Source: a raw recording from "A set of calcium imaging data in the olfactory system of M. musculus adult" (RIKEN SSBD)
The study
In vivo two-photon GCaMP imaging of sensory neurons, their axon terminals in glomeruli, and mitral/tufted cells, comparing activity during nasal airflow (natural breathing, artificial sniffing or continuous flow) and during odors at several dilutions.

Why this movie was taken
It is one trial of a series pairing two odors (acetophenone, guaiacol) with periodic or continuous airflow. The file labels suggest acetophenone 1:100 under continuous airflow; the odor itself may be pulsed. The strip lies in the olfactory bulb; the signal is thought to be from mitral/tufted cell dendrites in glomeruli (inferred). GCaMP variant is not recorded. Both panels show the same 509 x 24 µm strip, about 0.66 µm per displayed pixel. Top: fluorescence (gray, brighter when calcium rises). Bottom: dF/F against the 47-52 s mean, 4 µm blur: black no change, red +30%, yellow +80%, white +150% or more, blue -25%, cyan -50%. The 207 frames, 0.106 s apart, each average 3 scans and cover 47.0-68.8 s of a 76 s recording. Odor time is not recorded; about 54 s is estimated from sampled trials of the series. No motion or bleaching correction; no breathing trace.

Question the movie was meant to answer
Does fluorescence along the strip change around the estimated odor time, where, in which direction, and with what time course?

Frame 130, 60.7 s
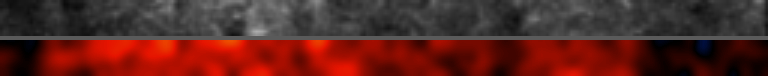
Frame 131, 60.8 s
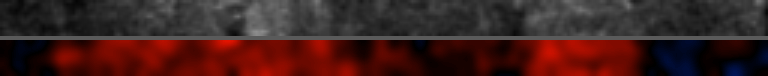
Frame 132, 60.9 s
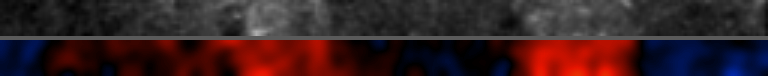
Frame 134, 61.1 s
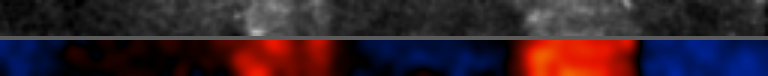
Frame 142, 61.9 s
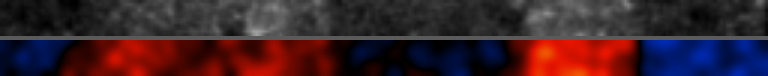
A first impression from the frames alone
A guaiacol-preferring glomerulus switches on when acetophenone stops and stays on for about 8 s. Seen: the inner group is near baseline during most of the odor, begins to rise at the first missed beat, ramps over 0.4-0.5 s and stays about 25-50% up to the end, in bursts. GCaMP decay in this movie (halving about every 0.1 s) cannot hold that level. The notes report that guaiacol drives this group hardest. Inference: besides disinhibition, three peripheral routes deserve testing. Acetophenone may antagonize this receptor while a residual ligand remains. Nasal enzymes may convert acetophenone into a more guaiacol-like product (other work reports enzymatic metabolism of acetophenone in the nose). Guaiacol left in the delivery line may reach the nose when the valve switches. The tight lock to odor offset favours release or antagonism over slow metabolite build-up.

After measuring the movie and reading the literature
A glomerulus that becomes active as acetophenone ends
In 3 of 3 acetophenone trials from a mouse olfactory bulb, a glomerulus that responds strongly to guaiacol stays nearly quiet during most of the acetophenone, becomes active around the last odor pulse (after it in 2 trials, starting before it in 1) and stays active for about six seconds or longer; the cause is untested.

Untested first: no blank valve switch, sensory-terminal imaging, mixture or blocker trial was available, so the cause is open.

Seen. The strip crosses several glomeruli. Pulsed acetophenone drives A, C and E on every beat, while the inner glomerulus D shows a brief onset bump and then little. In movie 130 D rises from 0.07 to 0.33 between frames 129 and 134 and stays near 0.32-0.35, with bursts, to the end. The after-state is present in 3 of 3 acetophenone trials; in 3 of 3 guaiacol trials D is driven at onset and lies below baseline afterwards. These are probably repeats of one glomerulus.

The first reader's timing needs narrowing. D passes half its plateau 0.32 s and 0.42 s after the last A beat in 130 and 131, but 0.42 s before it in 129; 130 also creeps up earlier. The lock to odor end therefore holds in 2 of 3. Activity lasts to the movie end in 2 of 3 and declines by 68 s in 129.

Could processing make it? Three-scan averaging blurs timing by about 0.1 s but cannot create a plateau of seconds. The colour panel shares one baseline, and the gray panel shows the same rise (about +100%). The 4 um blur and spill-over have the wrong sign, since neighbours fall as D rises. Local shifts are at most 2 um. The excerpt ends at 68.8 s and hides the true duration. A depth change cannot be measured directly, but an odor-specific one confined to some glomeruli in 3 of 3 trials is unlikely.

Inferred. In 131, the only periodic-flow acetophenone trial, D's mean rises by 0.4 while its airflow-locked amplitude is unchanged (0.053, 0.056), although true guaiacol beats modulate it by 0.31. With C near zero afterwards in 3 of 3, this weighs against guaiacol carried in the air, without excluding a trace or a ligand dissolved in mucus. I favour release from bulbar inhibition plus a tonic drive (about 45%). Against it: D is never below baseline in the raw signal during acetophenone, the rise precedes odor end in 129, and a published study finds that M/T suppression usually follows reduced glutamate input (PMC8059884). Receptor antagonism (about 20%) and mucosal ligand or metabolism (about 15%) remain.

Nearest opened paper: PMC3578271, offset-locked juxtaglomerular neurons attributed to the glomerular network. What remains new is a seconds-long whole-glomerulus example for this odor pair, not found in the searches made; the source paper could not be read. A repeatable new case of a known kind.

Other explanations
1) Acetophenone antagonism or inverse agonism at D's receptor, then release with residual ligand (inferred, about 20%). For: fast rise in 2 of 3; OSN antagonism is common (PMC7335155). Against: needs an agonist throughout, rise precedes offset in 1 of 3, brief onset bump in D in 3 of 3 (partly spill-over). Untested.
2) Mucosal or metabolised ligand (about 15%). For: tonic, not sniff-locked in 131; gradual rise before offset in 129 and weakly in 130; acetophenone is converted to methyl salicylate (PMC5579037). Against: the steep step after the last beat in 130 and 131 needs added suppression. Whether the metabolite drives D is untested.
3) Guaiacol or another residue in the line (about 8%). Against: after acetophenone C stays near 0 (at most 0.06) in 3 of 3, while guaiacol drives C in 3 of 3; in 131 D gains no airflow-locked signal, though real guaiacol beats modulate it by 0.31 in 136. Not excluded: trace guaiacol reaching only D, or a valve artefact. File numbers 129-131 come before 133-136 but are not proof of order.
4) Intrinsic persistent discharge or feedback from cortex (about 10%). For: D bursts before odor and more strongly afterwards (SD 0.035 to 0.075 in 130, 0.030 to 0.055 in 129; only 0.050 to 0.058 in 131). Not separable here.
5) Motion, scattered light, slow indicator or display (about 2%). Against: local shift at most 1 pixel, neighbours falling while D rises, fast decay, 3 of 3 repeat.

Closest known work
Nearest opened: PMC3578271 (passages). Juxtaglomerular neurons in mouse bulb in vivo with OFF responses locked to odor offset; the authors attribute OFF and inhibited responses most likely to the glomerular network. Same: calcium rise at odor end. Differs: single juxtaglomerular cells and transient responses. Left as new, within what I could search: one whole glomerulus, guaiacol-responsive, with a seconds-long state after acetophenone, n = 3 trials.
PMC8059884 (passages): diverse glutamate and calcium time courses in MT cells, slow rises and prolonged decay after offset; MT suppression nearly always accompanied by reduced glutamate. This counts against my circuit reading and keeps the input-level rivals open.
PMC7335155 (passages): widespread OSN antagonism in mixtures; no offset release in passages read.
PMC5579037 (passages): CYP1a2 converts acetophenone to methyl salicylate; no guaiacol or glomerular imaging in passages read.
PMC3610170 (passages): apparent offset responses from sniff bursts in awake mice. In 131 the E rhythm has equal amplitude before and after (0.290, 0.296); breathing in 129 and 130 is not recorded.
PMC11908152 (passages): M/T glomeruli including acetophenone; no offset result in passages read.
Not opened: Patterson 2013 PMC3761593 (not in collection), odor afterimage; Matsumoto 2009, persistent mitral discharge (both known only as citations).

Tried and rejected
Spill-over: regression of D on C and E beats gives beta at most 0.06; the edge of C falls to about 0 after odor while D's core rises. D's right edge is contaminated during odor (0.14-0.24 in 129 and 130), so the core was used for timing.
Shared motion or breathing: D bursts in 130 correlate -0.14 to 0.13 with other groups.
Early alignment by phase correlation gave spurious shifts in guaiacol movies; repeated with a local lag test, at most 1 pixel.
Replay of guaiacol: same boundaries, but within-glomerulus patterns correlate 0.51-0.70 with guaiacol against 0.88-0.94 among after-states. Focus or saturation differences could contribute, so no claim about separate dendrites is made.
Withdrawn: that E stays below baseline after acetophenone. In 130 it does, but in 129 it rises to 0.12 and in 131 it returns to about 0.03-0.08.
Withdrawn: that the tight lock separates receptor from circuit release.

